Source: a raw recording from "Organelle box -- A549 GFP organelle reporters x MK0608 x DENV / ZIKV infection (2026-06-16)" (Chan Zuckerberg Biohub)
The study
Live A549 human lung adenocarcinoma cells carrying one GFP organelle marker and one mCherry virus reporter are filmed with or without dengue or Zika virus, and with MK-0608 (blocks viral genome replication) or its solvent DMSO.

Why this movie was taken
It is one of nine fields of well A3, the uninfected DMSO control for the G3BP1 set; the set's other wells are uninfected with 30 µM MK-0608, and dengue-infected with DMSO or with the drug. Top left: GFP-G3BP1 (a stress granule marker), maximum projection that may not span the whole cell depth. Top right: label-free phase, one plane. Bottom left: mCherry pAL40, a dengue infection sensor; from general knowledge, such sensors are anchored in the endoplasmic reticulum and enter the nucleus once cut by the viral protease. Bottom right: merge, GFP green, mCherry magenta. Spinning-disk confocal, 0.353 µm per pixel. Only 4 frames, at 0, 6, 12 and 18 h after the first; cells can move, divide or detach unseen between them. Contrast is fixed, gamma 0.7, and the brightest parts can saturate; bleaching, drift and focus are uncorrected.

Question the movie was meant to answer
Without virus or drug, how are G3BP1 and the sensor distributed in the cells, and does either, or the cells themselves, change over 18 h?

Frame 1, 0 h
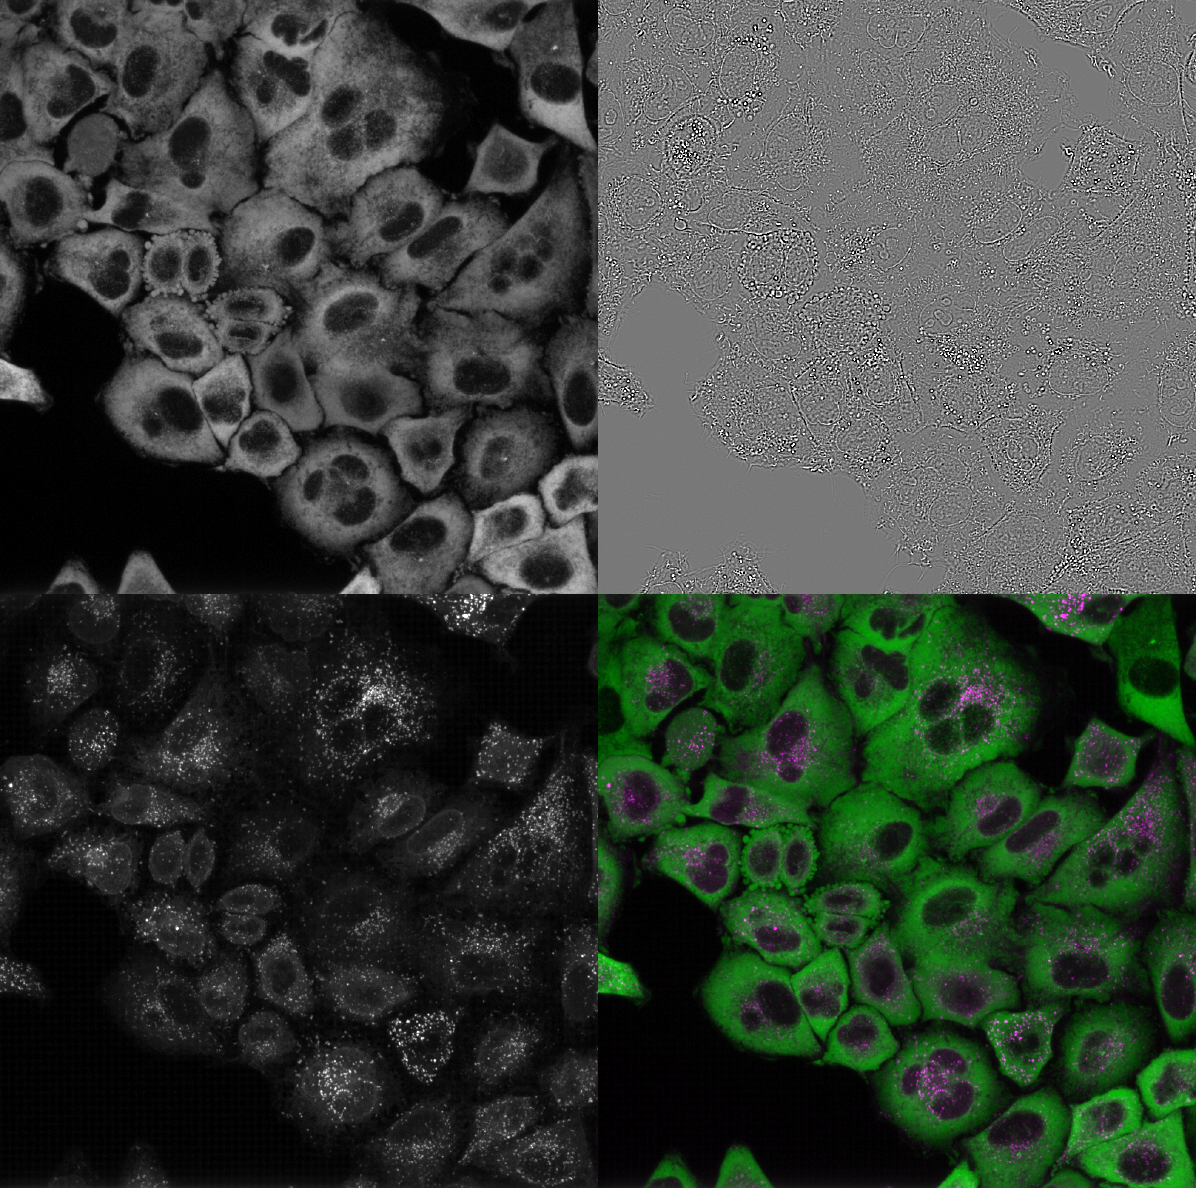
These A549 epithelial cells are in their resting, uninfected state, with translation apparently unstressed. G3BP1 is an RNA-binding protein that stays dispersed in the cytosol while ribosomes are busy. In other work, when initiation stalls, it condenses with the released mRNA into stress granules, and dengue-infected cells resist forming them under arsenite [PMC5344523]. Here GFP-G3BP1 fills the cytoplasm evenly and is largely excluded from nuclei; the few tiny specks in some cells fall well short of a granule response. Its level varies from cell to cell, probably reflecting expression and cell thickness.

The sensor should stay tethered to the ER unless a viral protease releases it to the nucleus. It forms a faint cytoplasmic haze, rims some nuclei and gathers in bright, mostly perinuclear puncta, perhaps lysosomes or aggregates of mCherry. Most nuclei stay dim, so this sets the baseline for uncleaved sensor, including any weak nuclear background. A cell near the upper edge has G3BP1 but no detectable sensor, so it could not report infection.

The population is growing as a patchy sheet, with about a fifth of the field still open. One rounded cell has lost the nuclear exclusion of G3BP1 and is probably in mitosis, though no chromosome band shows. Two closely paired sets of small cells with blebbing margins and re-formed nuclei look like daughters just out of mitosis. Several large cells hold multiple or lobed nuclei, suggesting earlier failed divisions.

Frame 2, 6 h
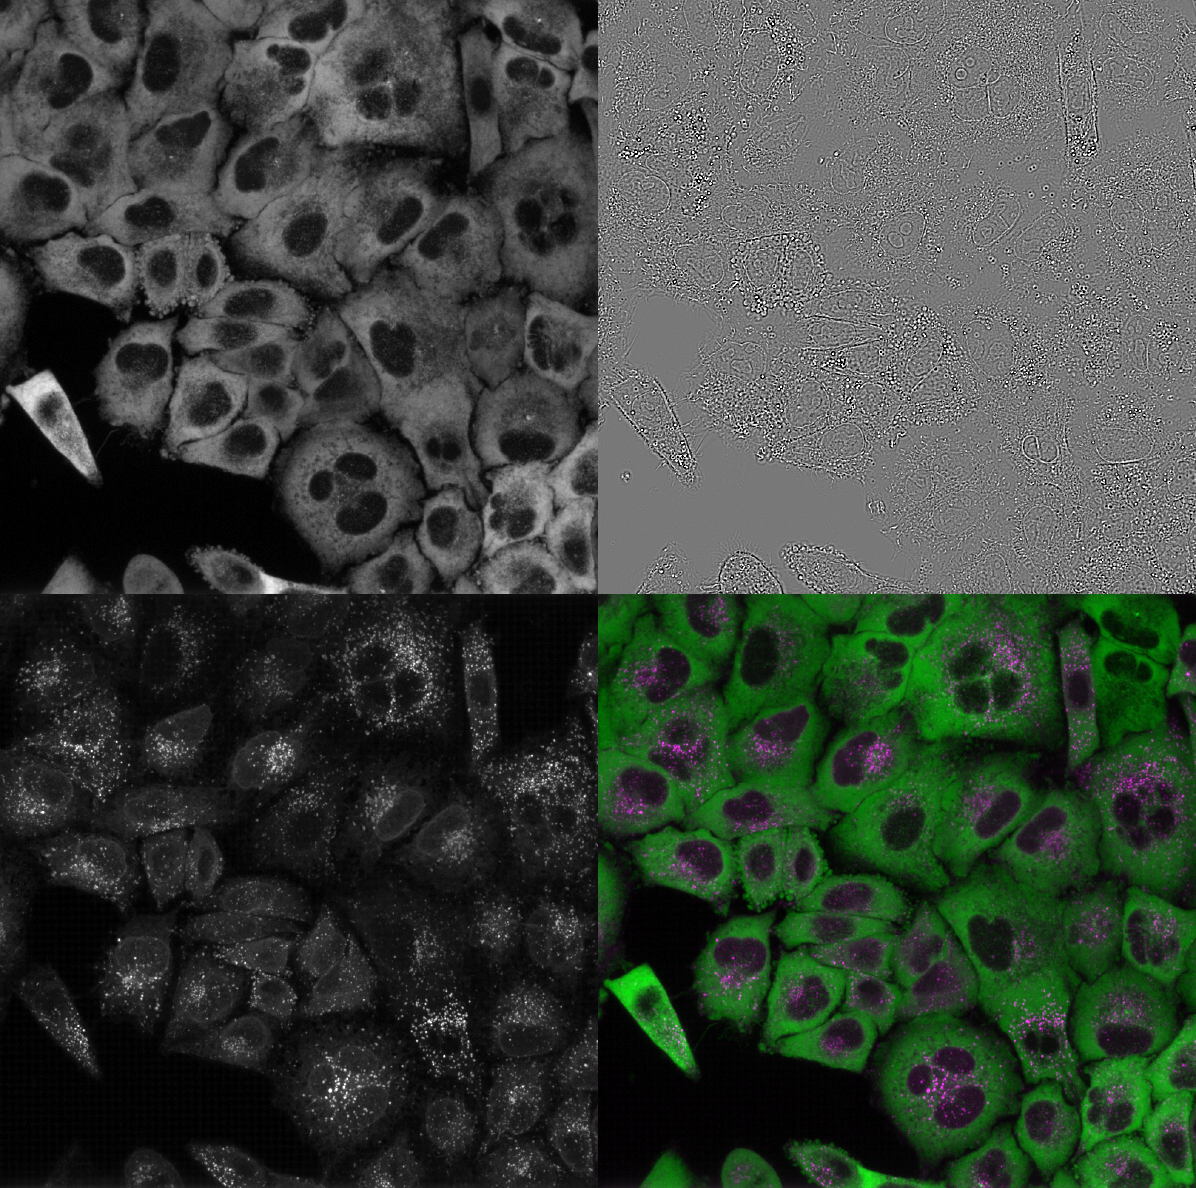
The uninfected cells keep growing and moving over these 6 h without stress or reporter activation. GFP-G3BP1 stays dispersed through the cytoplasm with no granule assembly, suggesting translation is still running, and the sensor keeps its perinuclear puncta and faint haze while nuclei stay dim, as expected without viral protease.

The two presumed daughter pairs remain side by side. One has flattened into long cells with blebs left mainly at one end, supporting recent mitosis; the other has spread but still blebs along its edges, probably longer than postmitotic blebbing usually lasts, so its recovery is slow or something else sustains the blebs. Below them, two cells with unusually smooth G3BP1 and a bright sensor haze have given way to four smaller ones of the same character, probably through unseen divisions.

Where the rounded cell stood, a flat cell rich in sensor puncta and refractile granules now shows two nuclei with no visible boundary between them. If it is the same cell, it may have left mitosis without completing cytokinesis, though two overlapping cells could look alike.

Cells have also spread into the upper gap, while a G3BP1-bright cell has entered the lower one as a tapered wedge, consistent with migration. The large trinucleate cells remain intact, so their multinucleation is a lasting state rather than a passing stage of division.

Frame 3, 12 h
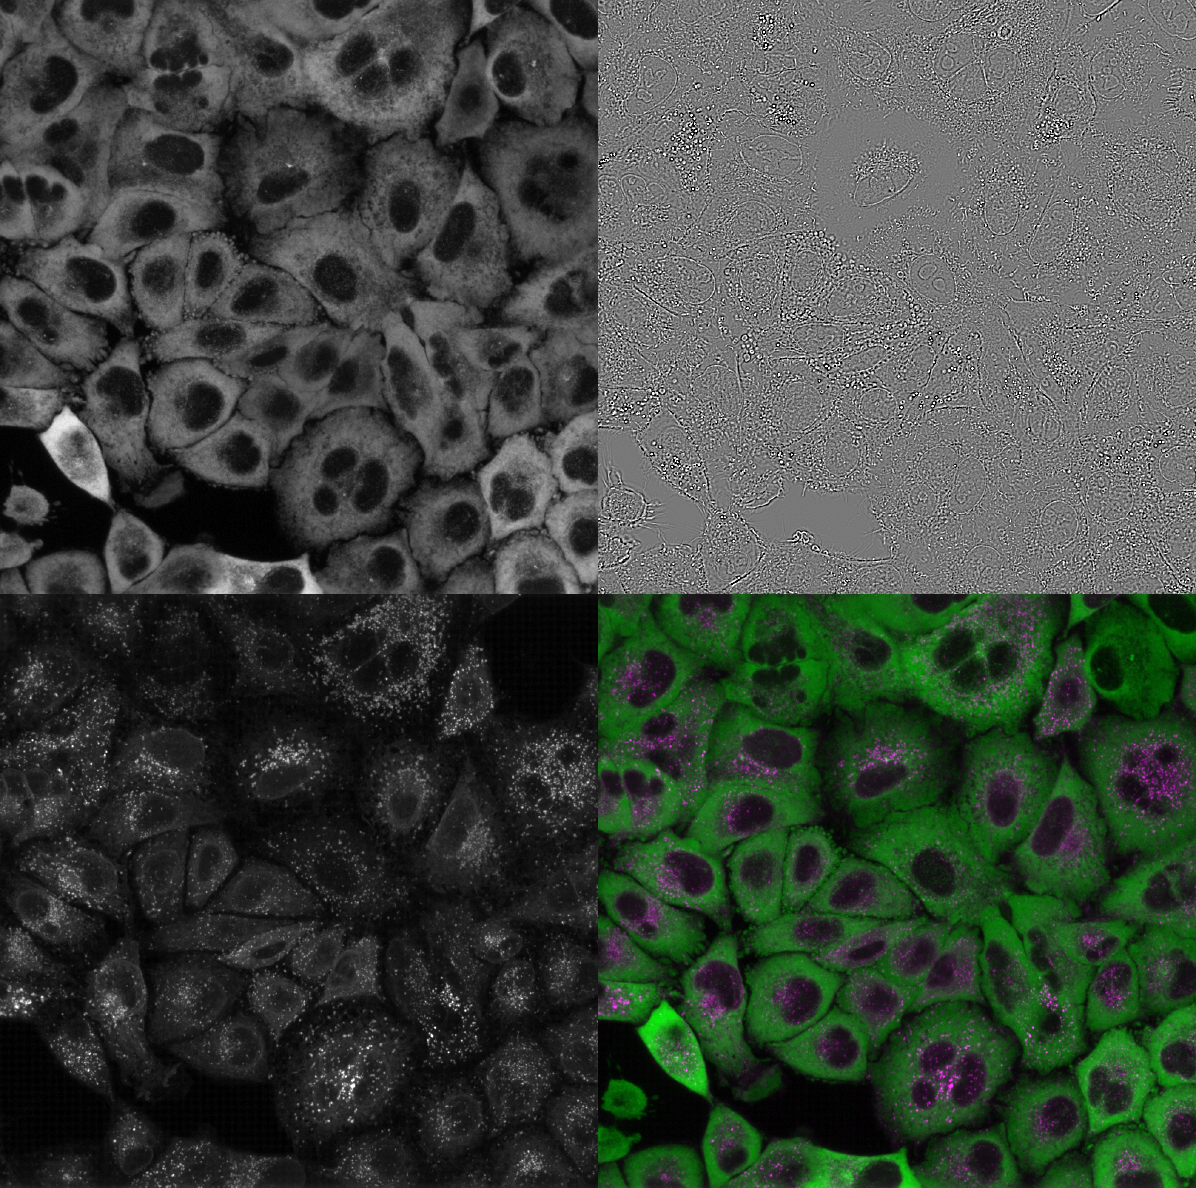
The uninfected sheet keeps closing its open space over these 6 h, still without a stress or reporter response; open area has fallen from about 13% to 6% of the field. Cells advance into the lower gap from several sides: one puts out a thin lamella, and small cells now occupy it, one of them with a spiky margin and no detectable sensor. The G3BP1-bright cell has become a spindle touching a cell below, so migration probably adds to growth here.

Division contributes too. Near the upper edge, a large cell with one oval nucleus and little sensor has been replaced by two cells of the same character facing each other across a new boundary, with refractile granules shared between them. Their nuclei are lobed, with small satellite nuclei in at least one, as if chromosomes had been re-enclosed in several pieces. A second tightly apposed, mirror-like pair with lobed nuclei lies at the left margin and probably arose the same way. Imperfect segregation is possible, but lobing can also be a passing stage of nuclear re-formation.

G3BP1 stays dispersed. The large central cell has an isolated speck beside its nucleus, near its sensor puncta; a similar speck seen there at 6 h suggests a stable juxtanuclear structure rather than stress granules. Sensor puncta remain perinuclear and nuclei mostly dim.

Both earlier presumed daughter pairs have spread or separated, yet several members still carry marginal blebs, so persistent blebbing is not just mitotic exit.

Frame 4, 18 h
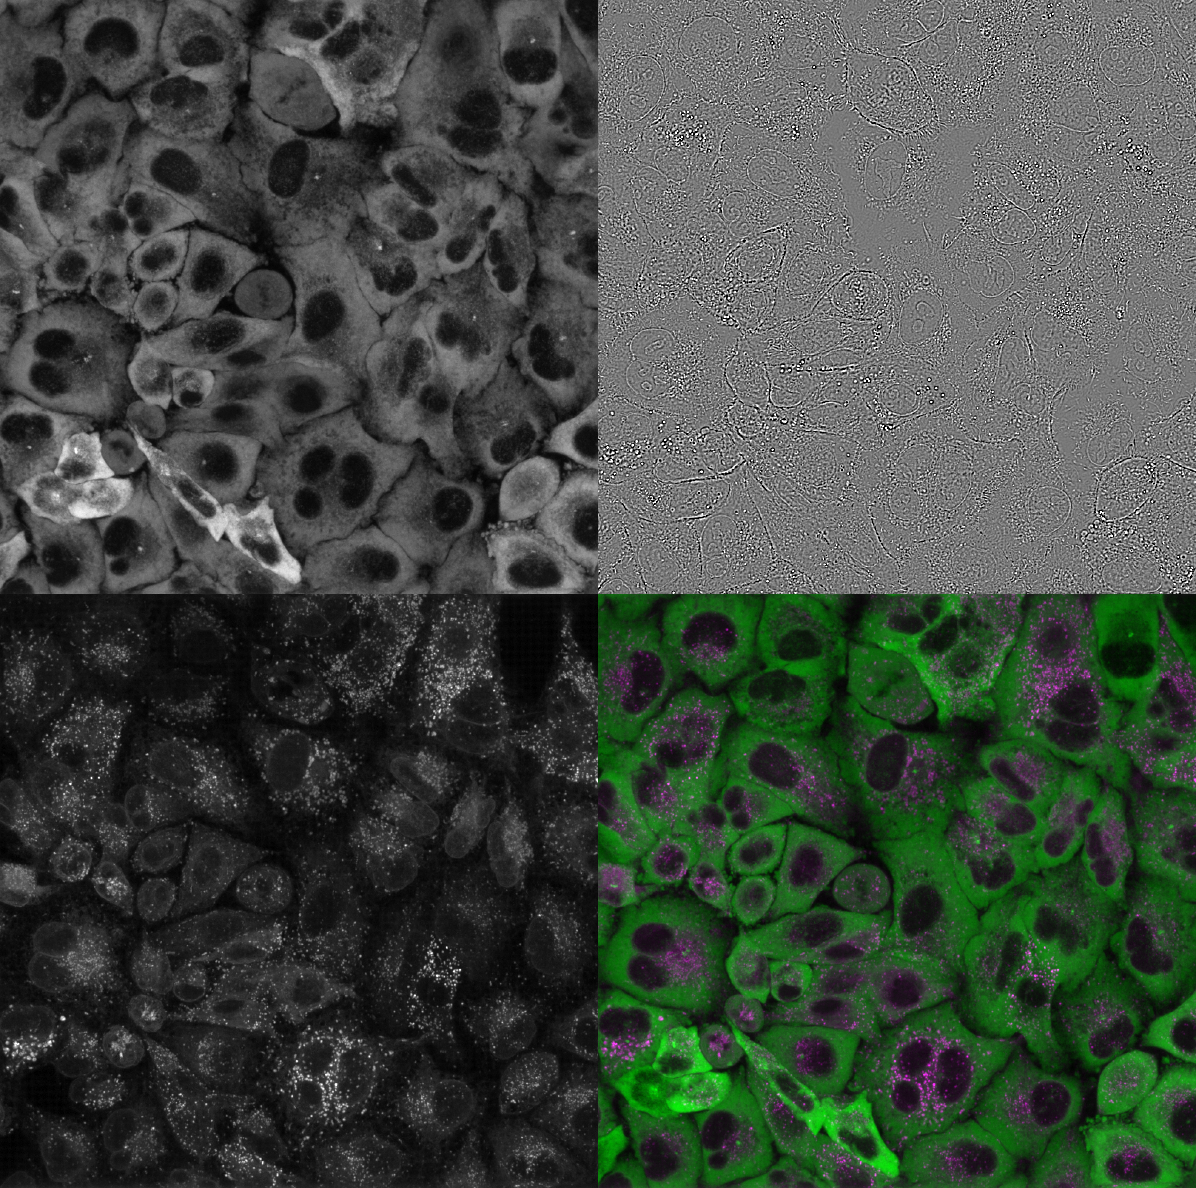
The uninfected cells have closed the lower gap by spreading, migrating and probably dividing, leaving under 2% of the field open, and several are now in mitosis despite near-confluence. Scattered cells have rounded up and lost most nuclear exclusion of G3BP1, as expected once the nuclear envelope breaks down. Two show a faint G3BP1-poor band across the middle, probably chromosomes at metaphase: one is about 19 µm across, the other about 30 µm with an irregular band, perhaps a polyploid cell. Two neighbouring round cells of only 13-15 µm each hold a curved G3BP1-poor patch and a central burst of sensor puncta; they may be sisters finishing division, though injury could also round and shrink them. Sensor in rounded cells cannot be read for nuclear entry.

The facing pair near the upper edge now has more compact, rounder nuclei without visible satellites, so much of their lobing was probably temporary. Small cells with beaded margins sit where one blebbing pair lay, possibly its kin. Two G3BP1-bright spindle cells lie end to end in the former gap and may be kin of the bright cells seen earlier. The trinucleate cell has stayed intact and become polygonal against its new neighbours.

Isolated G3BP1 specks, mostly near nuclei, now appear in more cells but fall far short of a stress granule response. Interphase nuclei remain mostly dim for the sensor. At least two cells, one near the upper edge and a G3BP1-bright one beside the former gap, have no detectable sensor and could not report infection. Over 18 h, the population grew denser while both baselines held.

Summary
Uninfected A549 cells keep G3BP1 dispersed in the cytosol while translation is unstressed, and their sensor should stay ER-tethered without a viral protease to cut it. At 0 h, GFP-G3BP1 fills the cytoplasm and is largely excluded from interphase nuclei. The sensor forms a faint haze, rims some nuclei and gathers in mostly perinuclear puncta. Two small, blebbing pairs look like recent daughters.

By 6 h, one pair has flattened, the other still blebs, and cells have filled much of the upper gap. Between 6 and 12 h, a cell near the upper edge probably divides into a facing pair with lobed nuclei, which look rounder by 18 h; meanwhile cells enter the lower gap as spindles and lamellae. By 18 h, they have closed it, probably by spreading, migration and unseen divisions together, and open area has fallen from about 20% to under 2% of the field. Several rounded cells, two with a metaphase-like band, are then probably in mitosis. A similar rounded cell with even G3BP1 at 0 h suggests that division is not confined to the end. A trinucleate cell near the lower gap stays intact throughout.

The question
Partly answered. All four frames show dispersed cytoplasmic G3BP1 with no granule response, only isolated specks that appear in more cells at 18 h. Another field of this well already has such single juxtanuclear specks in many cells at 0 h, so they belong to the baseline. The sensor keeps its puncta and haze, and median nuclear signal stays near 0.7 of the adjacent cytoplasm. In one field of the infected DMSO well at 18 h it is nearly tenfold, and some cells there hold many bright G3BP1 foci, so the view can reveal both responses. In a few crowded cells here at 18 h, sensor signal overlaps the nucleus, and a nuclear source cannot be told from signal above or below it.

The cells do change: they become denser, close the gap and change neighbours. Typical G3BP1 signal stays within about 6% while typical sensor signal rises by about a quarter, perhaps because crowded cells are thicker; uncorrected bleaching and focus prevent firm claims about expression. Brief stress granules or mitoses could fall between frames. One field cannot establish the baseline for the whole well or show what virus or drug does.

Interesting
1. Cells with G3BP1 but no detectable sensor occur near the upper right in every frame, one clearly at 0 h and two adjacent at 6 h. Others appear beside the lower gap, one spiky at 12 h and one G3BP1-bright at 18 h. Loss or silencing of the reporter, passed on at division, would explain this. Their presence is fairly certain, their kinship a guess. Frequent imaging, sorting and reporter DNA measurement would test it; in infected wells, such cells would be blind to virus.

2. Multinucleate and lobed cells are common. One trinucleate cell persists for 18 h, whereas the facing pair's lobed nuclei become rounder within 6 h, so lobing can be temporary and multinucleation lasting. The cell rounded at 0 h may have become the binucleate cell at its site at 6 h. Failed cytokinesis or missegregation is likely, cell fusion less so. A histone marker imaged every few minutes would distinguish them.

3. Some cells bleb for hours: one presumed daughter pair does so from 0 to 12 h, and small cells at its site and another cell elsewhere have blebbed edges at 18 h. Sustained cortical contractility is plausible, early injury possible; confidence is moderate. Mild ROCK inhibition, with a caspase or membrane-integrity dye, would separate them.

